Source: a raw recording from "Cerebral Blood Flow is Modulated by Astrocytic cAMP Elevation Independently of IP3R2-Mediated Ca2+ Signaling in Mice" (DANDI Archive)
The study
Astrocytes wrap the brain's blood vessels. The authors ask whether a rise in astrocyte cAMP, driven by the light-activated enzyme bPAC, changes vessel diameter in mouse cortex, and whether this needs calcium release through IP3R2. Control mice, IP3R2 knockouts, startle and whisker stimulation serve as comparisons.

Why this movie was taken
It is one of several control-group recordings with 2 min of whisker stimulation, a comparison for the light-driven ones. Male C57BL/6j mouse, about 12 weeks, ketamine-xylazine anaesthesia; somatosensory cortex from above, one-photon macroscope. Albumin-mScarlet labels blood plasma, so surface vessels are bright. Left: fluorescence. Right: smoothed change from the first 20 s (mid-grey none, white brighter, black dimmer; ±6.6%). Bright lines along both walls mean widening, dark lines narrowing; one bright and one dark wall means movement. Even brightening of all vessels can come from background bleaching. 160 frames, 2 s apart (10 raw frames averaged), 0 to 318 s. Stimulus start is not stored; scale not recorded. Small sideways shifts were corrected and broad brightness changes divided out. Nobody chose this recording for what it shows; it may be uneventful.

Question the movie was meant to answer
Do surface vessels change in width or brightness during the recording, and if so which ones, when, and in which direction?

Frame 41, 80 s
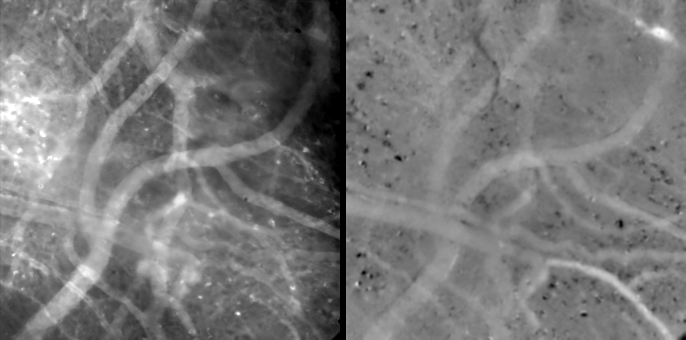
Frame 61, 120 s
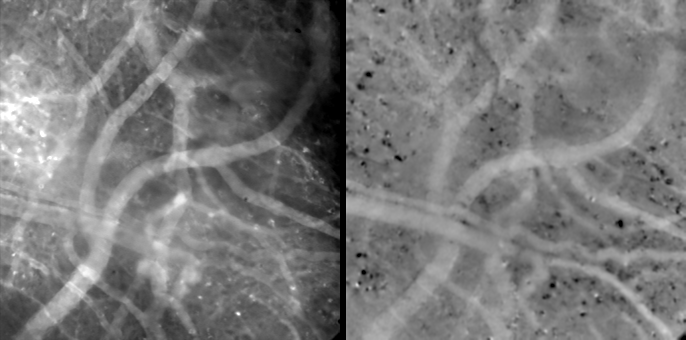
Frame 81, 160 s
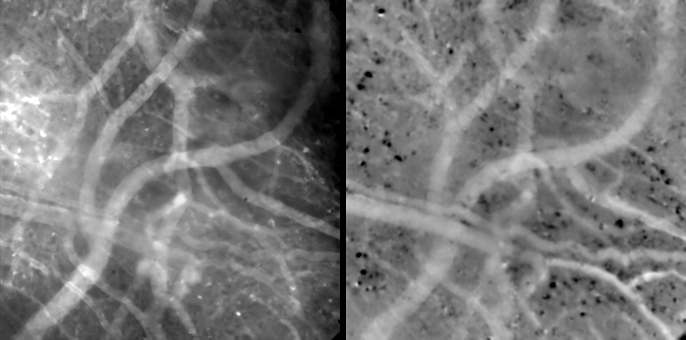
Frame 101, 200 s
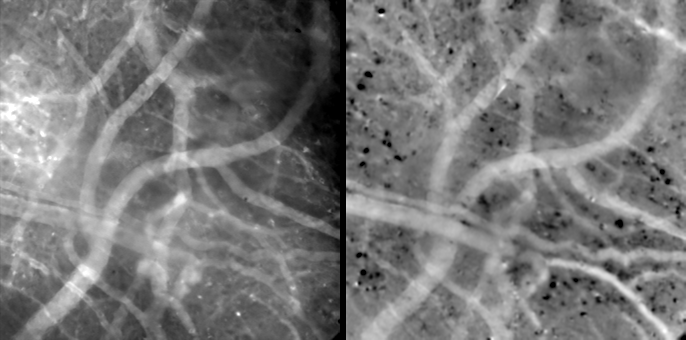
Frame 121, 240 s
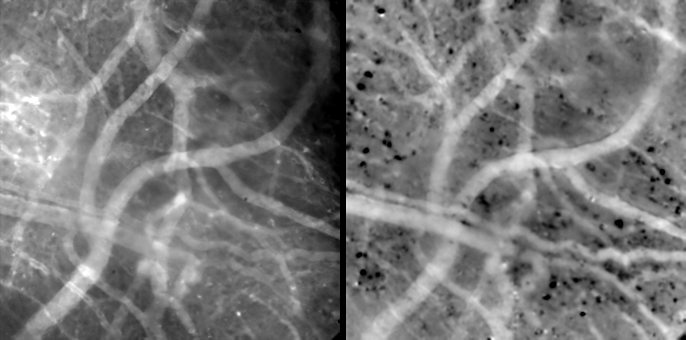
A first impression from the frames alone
A vessel nearly invisible to the plasma label switches on at 46 s and then flips between filled and nearly empty at an almost fixed width. Seen: the arc is barely distinguishable to 44 s (weakly dark at 0 and 18 s). It is bright along its length at 54 s, weak at 72, 90, 118, 154, 240 and 290 s, and very bright at 98, 144, 254 and 308-318 s. The notes time several switches at 2 s or less. The signal fills a line of nearly constant width, with no paired wall lines. Inference: the plasma fraction or lumen depth changes, rather than the in-plane diameter. Candidates are intermittent perfusion of a flattened vessel, plasma alternating with packed red cells at an upstream branch point, or an upstream muscle gate. Smooth-muscle vasomotion along a round arteriole should move the walls. The rising peaks partly include the slow brightening shared by all vessels, but the troughs do not disappear.

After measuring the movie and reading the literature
Brain vessel core swaps red cells for plasma
In one recording of an anaesthetised mouse, one small surface vessel keeps its width while its core brightens and dims within about two seconds, most likely because its blood varies between packed red cells, which hide the plasma dye, and plasma-rich blood.

Red cells were not labelled, raw 5 Hz frames were not available and the stimulus time is not stored. What follows about red cells, flow direction and cause is therefore inference from one vessel in one movie.

A thin arc below the trunk is hard to see for 44 s, then brightens along its whole length and fluctuates strongly to the end. This is real. Its core exceeds the earlier maximum in 15 of 18 frames at 46-80 s and 116 of 119 after, with 22 of 159 successive changes above 8 units, while the flanks vary by 0.2. Focus, repeats and saturation do not explain it. Averaging and the brightness correction may shape the slow ramp, and may blur sharper switching, but cannot make the fast swings.

Width hardly changes: the signal has the same width at small and large amplitudes, and one centre-peaked shape holds 93-96% of fast variance. The same method finds paired walls on dilating vessels in sister movies. Two words of the first reader fail. The vessel is not 'nearly empty' early on, when two bright rims flank a dark core in 23 of 23 frames. It does not 'flip' at this sampling, since brightness is unimodal.

Rims round a dark core suggest a plasma layer around packed red cells; plasma fills the core when they thin out. Against this, rims are seen in few dim frames after 120 s (2-5 of 13). The best support is the side branch. Its brightness maps onto the branch side of the arc in 6 of 6 bins left of the junction, fading with distance (partial r 0.78 to 0.50), in both halves of the movie. It is weak in 3 of 3 bins to the right (0.26-0.32). That weak right-hand signal shows some leakage. Streams of unlike composition side by side are expected where flows meet, and flattening of the lumen would not make them. I put changing red-cell content at about 75%. Venous identity, a joining rather than leaving branch, and the cause are untested; the vessel may be dural.

Milder core filling occurs in five vessels in three of four other movies (one the same animal), and in two other vessels here. The large ramp with large swings occurs in none of the four, although isolated steps do.

The source paper was not found; only its record was read. The nearest paper opened, PMC10622421, shows time-varying red-cell counts in retinal vessels. What is left is a clear example in a surface brain vessel from plasma label alone, and a reminder that brightness need not mean diameter.

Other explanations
1. Lumen depth (flattening) at fixed in-plane width: about 10%. For: no lateral widening; later dim frames mostly lack rims. Against: early dark core between rims, one-sided branch stream.
2. Arteriolar wall movement as direct cause: about 3%. Against: width does not rise with brightness; vessel diameters elsewhere vary 0.2-0.7% with arc correlations no larger than 0.27 at any lag. A remote gate altering red-cell supply stays possible inside the main explanation.
3. True emptying and refilling: about 5%. Against: rims in the dim state early; later dim frames do not test it well.
4. Focus, motion, brightness correction or averaging: about 3%. Against: no sharpness link, flank sd 27 times smaller, neighbours do not follow. The flank anticorrelates with the core (-0.83) at tiny size, probably the broad-brightness correction. The correction and background bleaching can add to the slow ramp but not the fast swings. Averaging can blur two states but cannot create fast swings.
5. Remainder, about 4%: unlisted.
Identity, not exclusive: a dural venule above the cortex, roughly 30-40%; a related study thinned the skull until dural vessels showed. Depth not measurable.

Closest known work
Nearest opened: PMC10622421 (passages): rat retina, labelled red cells and plasma; red-cell counts, a haematocrit proxy, vary over time and between vessel segments. Same: temporal haematocrit variation in small vessels. Different: retina, cells counted directly. Left as new: a surface brain vessel seen with plasma label only, core filling at fixed width, one-sided stream from a side branch; one vessel.
PMC6750893 (passages): mouse cortical capillaries; red-cell partitioning at bifurcations makes haematocrit uneven and flow fluctuate; mostly time-averaged.
PMC10487464 (passages): same label, macroscope and thinned skull; in the passages read, arteriole diameter, not core brightness.
PMC6277127 (abstract), PMC7571285 and PMC6941945 (abstracts): not opened; simulated cortical haematocrit and red-cell phase separation.
Established knowledge, not tested here: laminar streaming at venous confluences and cell-free plasma layers at walls.

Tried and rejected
Two-state model: one component preferred. Dominant rhythm: none. Lagged arc-diameter link: all |r| 0.27 or less. Focus link: none. Absolute flat-top width fits were unstable on the sloping background (rho -0.99 in one stretch; in the branch, half-width rose with amplitude, rho 0.54), so difference profiles were used; their branch sigma is 3.00 with rho -0.05. The claim that most later dim frames show rims was tested and withdrawn. The first stream test gave right-hand differences of 0.7 against up to 2.2 on the left; repeating it with the local core held constant kept the left-right contrast. Flow direction: not possible at 2 s. Ten searches found neither this pattern nor the source paper.

